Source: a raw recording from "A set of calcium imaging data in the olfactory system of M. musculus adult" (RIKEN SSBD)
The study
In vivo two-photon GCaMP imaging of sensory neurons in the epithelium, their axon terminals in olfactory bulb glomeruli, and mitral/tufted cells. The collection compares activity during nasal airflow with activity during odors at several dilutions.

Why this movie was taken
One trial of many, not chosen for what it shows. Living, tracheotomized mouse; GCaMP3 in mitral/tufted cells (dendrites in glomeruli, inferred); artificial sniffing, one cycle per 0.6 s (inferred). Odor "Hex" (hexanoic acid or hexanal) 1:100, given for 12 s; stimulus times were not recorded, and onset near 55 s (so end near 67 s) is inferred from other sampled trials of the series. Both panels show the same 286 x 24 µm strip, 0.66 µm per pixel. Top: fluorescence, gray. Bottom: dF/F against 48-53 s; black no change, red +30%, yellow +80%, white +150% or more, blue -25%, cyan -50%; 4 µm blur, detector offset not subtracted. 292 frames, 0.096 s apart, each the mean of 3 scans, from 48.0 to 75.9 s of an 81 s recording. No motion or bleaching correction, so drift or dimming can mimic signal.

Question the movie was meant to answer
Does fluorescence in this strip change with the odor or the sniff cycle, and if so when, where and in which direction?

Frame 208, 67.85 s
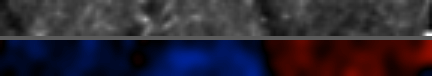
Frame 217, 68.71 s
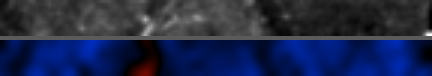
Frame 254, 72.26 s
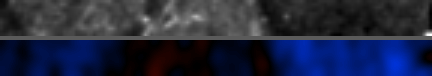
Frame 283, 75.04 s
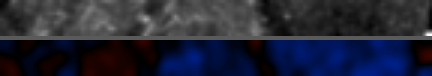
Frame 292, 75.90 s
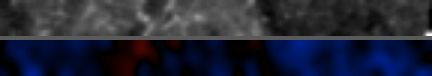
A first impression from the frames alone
The most strongly driven tufts lose resting calcium and airflow rhythm for at least 8 s after odor, while the end glomerulus keeps pulsing. Seen: the dim half crosses baseline near 68 s, sits about 10-17% below it to the end of the movie, and its 0.6 s ripple falls to about 1-2% from about 4%. The end tufts still pulse at the sniff period. Notes: sibling trials repeat the decrease, and other recordings start bright again. Known: a GCaMP3 tail cannot last this long or go below baseline. Inference: odor-driven adaptation may cross over to the mechanosensitive airflow response of the same sensory neurons, so strong odor silences a glomerulus to air alone. Lingering GABA inhibition of the tufts or sensory terminals, or hyperpolarization after firing, are alternatives. Losing level and rhythm together suggests that part of the baseline calcium was itself airflow-driven.

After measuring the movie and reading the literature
Strongly driven glomerulus goes quiet after odor
In four of four trials in one mouse, the patch of smell-relay dendrites that had responded most strongly to a 12-second odor then stayed dimmer than before it and nearly stopped fluctuating for at least 8 seconds, while a neighbor kept pulsing with each artificial sniff; the cause is untested.

The tests that would name the cause are missing: no input imaging, blockers, blank trials, other dilutions or airflow-off periods come with this set. What follows is one strongly driven glomerulus, four trials, one mouse.

The strip crosses several presumed glomeruli whose mitral/tufted dendrites pulse at the 0.6-s artificial sniff even without odor. Odor about doubles the dim right one and raises left and center by roughly 30%.

The observation holds in 4 of 4 trials. About a second after the inferred odor end the right glomerulus falls through its resting level and stays 10-14% below it to the end of the excerpt. Every sniff-cycle mean from 69 s is lower than every pre-odor one. Subtracting the change of the nearby gap leaves 7-14 points. Its sniff ripple falls from 3.3-4.4% to 1.3-1.6%, 25-36% of its absolute size; left keeps 59-76%, and a sliver at the right edge pulses as before. Adding the old ripple back to the quiet trace is detected at once. In trial 14 the ripple loss is less clean: only 4 of 10 short windows fall below the weakest baseline window, against 10 of 10 in the others.

Three results narrow the first reader's story. Left and center also drop below rest, by 3-9%, and not in order of their odor response. The right glomerulus loses its slow, non-sniff fluctuations as well. And before odor its ripple already shrinks when it is dim; extending that relation to the post-odor level predicts almost no ripple. So level and rhythm behave as one quantity, and no loss specific to airflow is shown.

General silencing of the driven glomerulus fits best (inference). It could arise from adapted sensory neurons, from inhibition in the bulb, or from hyperpolarized mitral/tufted cells. GCaMP3's nonlinearity could exaggerate the flattening. Bleaching or focus may add a few percent, but the right/left ratio has recovered at the start of the next-numbered file and shifts are small. Averaging and excerpting cannot create the change, but hide how it recovers.

The source paper, probably Iwata and colleagues 2017, could not be read and may plot these traces. The nearest opened result is PMC13066794, where glomeruli active during odor are suppressed afterwards in awake mice. PMC13116878 shows that resting glomerular calcium depends partly on airflow and spontaneous sensory firing, which allows fluorescence to fall below rest. What remains new is small: the near loss of sniff ripple and slow fluctuations together, which I did not find in the passages read.

The deciding test is to image sensory terminals in the same protocol across dilutions, with blank trials and with airflow stopped before and after odor.

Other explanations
1. Sensory-neuron adaptation crossing from odor to airflow response (first reader's reading). For: fits joint loss of level and rhythm; 30-s odor is known to reduce sensory input (PMC4585128). Against: slow, non-sniff fluctuations vanish too, and the ripple loss follows the level, so nothing specific to airflow is shown. About 25%, as one form of the best explanation.
2. Inhibition in the bulb or mitral/tufted hyperpolarization. For: PMC13066794 argues that sensory inhibition is unlikely to be the sole cause of post-odor suppression; output adapts more than input in PMC8474650. Against: no direct test. About 40%, as another form.
3. Indicator floor: GCaMP3 is nonlinear (established knowledge), so a modest calcium drop flattens ripple without equal loss of activity. For: baseline level-ripple relation extrapolates to near zero at the post level; ripple/(F minus display black) halves, 0.10-0.12 to 0.05-0.07. Against: extrapolation beyond the observed range, and the same relation arises if activity itself fell. About 30% as the main cause of the ripple loss; compatible with 1 or 2.
4. Bleaching, focus, drift or blood volume. Against: right/left ratio recovers in the next-numbered file, shifts small, puncta visible, gap steady in trial 12, edge keeps pulsing. For: image correlation falls and the gap dims 3-6% in three trials, so a few percent may be of this kind. About 8% for the whole effect.
5. Changed artificial sniffing at odor end. Left and center ripple also weaken somewhat, so a slightly weaker flow is possible, but the right edge is unchanged and period is kept. About 3% for the whole effect.

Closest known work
PMC13066794 (passages read): nearest. Mitral/tufted glomeruli, GCaMP6f, awake mice; glomeruli active during odor are suppressed after it, with odor-specific post-odor activity up to about a minute. Same: suppression of driven glomeruli at odor end. Different: awake, 5-s odors; sniff-locked ripple after odor not found in the passages read. Left as new: that the sniff ripple and slow fluctuations also nearly vanish, in one glomerulus.
PMC8474650 (passages read): output adapts more than input; most output glomeruli return to baseline after odor. Different: most did not undershoot; repeated pulses.
PMC4585128 (passages read): 30-s odor depresses later odor responses up to 4 min; title attributes this to reduced input. Different: odor probes, not airflow or resting level.
PMC13116878 (passages read): basal glomerular calcium depends on spontaneous and airflow-evoked sensory firing, which allows a drop below rest. Different: no seconds-scale post-odor loss found in the passages read.
PMC7378796 (passages read): sniff-locking of sensory and mitral/tufted signals; nothing found on loss after odor.
PMC3610170 (passages read): habituating sniff-locked signals during odor; no post-odor loss found.
PMC4463813 (abstract only): mitral afterhyperpolarization, a candidate mechanism.

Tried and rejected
Black clipping and a changed pump period do not explain the loss. Bleaching, drift and focus are unlikely as the main cause but may add a few percent. No consistent shift in sniff phase: relative phases move by up to about 23 degrees in varying directions. Rejected: that only the airflow response is lost, since slow fluctuations go too. Rejected: that only the right half falls below rest. Not supported: that the ripple loss is separate from the level drop. Recovery within the recording is inconsistent: right rises in trials 12 and 14 (-13.1 to -10.2%, -11.2 to -8.8%), hardly in 11 and 13.

Processing: no projection. Averaging three scans gives 0.096-s frames, about six per sniff, applied equally before and after odor, and cannot remove a 0.6-s ripple selectively. The dF/F panel is not needed, since gray values show the same. The excerpt ends at 75.9 s of 81 s and starts at 48 s, so recovery time and earlier drift are not seen. Uncorrected offset makes the quoted level percentages smaller than the true ones.

